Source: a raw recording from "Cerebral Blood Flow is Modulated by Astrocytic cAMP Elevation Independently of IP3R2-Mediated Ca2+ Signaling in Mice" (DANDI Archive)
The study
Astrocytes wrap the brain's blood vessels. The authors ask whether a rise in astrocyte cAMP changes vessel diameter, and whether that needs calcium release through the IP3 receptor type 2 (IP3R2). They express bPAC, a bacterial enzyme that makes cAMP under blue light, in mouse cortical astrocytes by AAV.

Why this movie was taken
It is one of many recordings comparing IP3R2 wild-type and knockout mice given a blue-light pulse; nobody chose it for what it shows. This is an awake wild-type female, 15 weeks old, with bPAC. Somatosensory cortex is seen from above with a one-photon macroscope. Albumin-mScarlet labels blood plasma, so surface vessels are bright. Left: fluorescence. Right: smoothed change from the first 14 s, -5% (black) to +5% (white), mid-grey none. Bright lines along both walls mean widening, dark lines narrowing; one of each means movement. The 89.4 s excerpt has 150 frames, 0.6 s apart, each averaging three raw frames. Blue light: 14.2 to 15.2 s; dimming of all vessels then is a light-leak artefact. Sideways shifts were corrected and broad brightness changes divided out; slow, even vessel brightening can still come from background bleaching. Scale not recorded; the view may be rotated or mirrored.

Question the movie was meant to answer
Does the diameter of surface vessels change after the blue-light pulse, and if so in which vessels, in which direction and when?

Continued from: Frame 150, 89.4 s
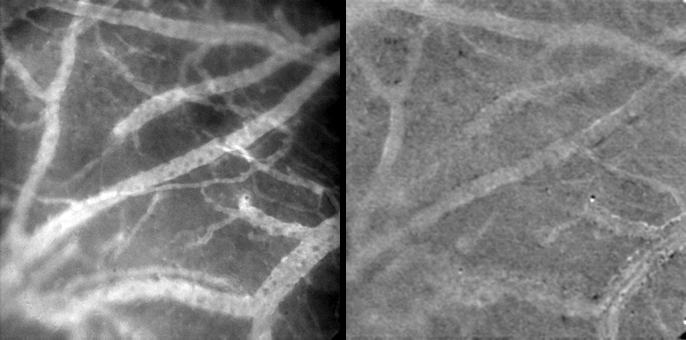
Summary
Arterial smooth muscle sets surface blood supply, while thin-walled veins mostly follow pressure and volume. The movie shows vessels fluctuating around their resting calibre, both before and after bPAC activation at 14.2 s. The slender vessel, a probable arteriole, darkened by 4.8 s, recovered by 6.6 s, and brightened at 9.6 and 12.6 s. After the light it brightened repeatedly, briefly at 25, 38, 45 and 48 s, then for several seconds at about 52–58, 65–72 (longest) and 82–88 s (strongest). Its changes travel: the far loops follow the stretch beside the diagonal vessel by about 0.6 s, before and after light, so pulsation or movement is a poor explanation. Spreading smooth-muscle tone or moving plasma filling remains. The diagonal vessel, its tributary and the opposite-flank vessel, probably veins, swelled 6–10% at 8.4 s, before light, and 8–11% around 41, 50 and 62 s, with smaller swellings at 74 and 80 s, emptying each time. They tended to narrow while the arteriole was full. Passive volume shifts, with tissue movement added, fit best. Artery and vein identities were inferred from form and behaviour only.

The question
Partly answered. No surface vessel shows a sustained change within 75 s of the pulse. At 15.6 s, just after it, wall lines are mainly one-sided and width is within about 1% of average. The probable veins widen transiently, most at 50.4 s, but barely more than at 8.4 s before light, so light need not be the cause. The probable arteriole brightens in episodes that become longer from 52 s, and stronger at 82–88 s, than any before light. Its profile did not measurably broaden, so dilation is not proved, and 14 s of baseline is too short to show that light caused the change. A small, late response remains possible, and one wild-type trial cannot test IP3R2.

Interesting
1. The probable arteriole's later episodes lasted about five to seven seconds, against one to two before light, and recurred about every 15 s. Astrocyte cAMP might strengthen vasomotion instead of setting a new calibre. Low confidence; arousal or chance could do this. Longer baselines, repeated pulses, bPAC-free controls and pupil and motion tracking would test it.

2. The arteriole's changes run in one direction along it. This is secure; whether tone or plasma content moves is not. In awake mice stimulus-evoked dilation spreads along pial arteries at about 1.15 mm/s [PMC7481125]. A calibrated scale, line-scan diameter and red-cell flux would decide.

3. Connected probable veins repeatedly filled over a few seconds and emptied faster, without matching arteriole dilation. In awake mice running dilates pial arteries by about 20% and veins by about 7% [PMC4181491], so ordinary running hyperaemia fits poorly; brief pressure changes may fit better. Motion, respiration and intracranial pressure recording would test it.

4. The broad vessels' dark mottling stays in place from 0 to 89.4 s, so flowing red cells cannot explain it. Wall-attached cells or wall structure are likelier. Two-photon imaging with leukocyte and smooth-muscle labels would decide, and would check artery and vein identities.

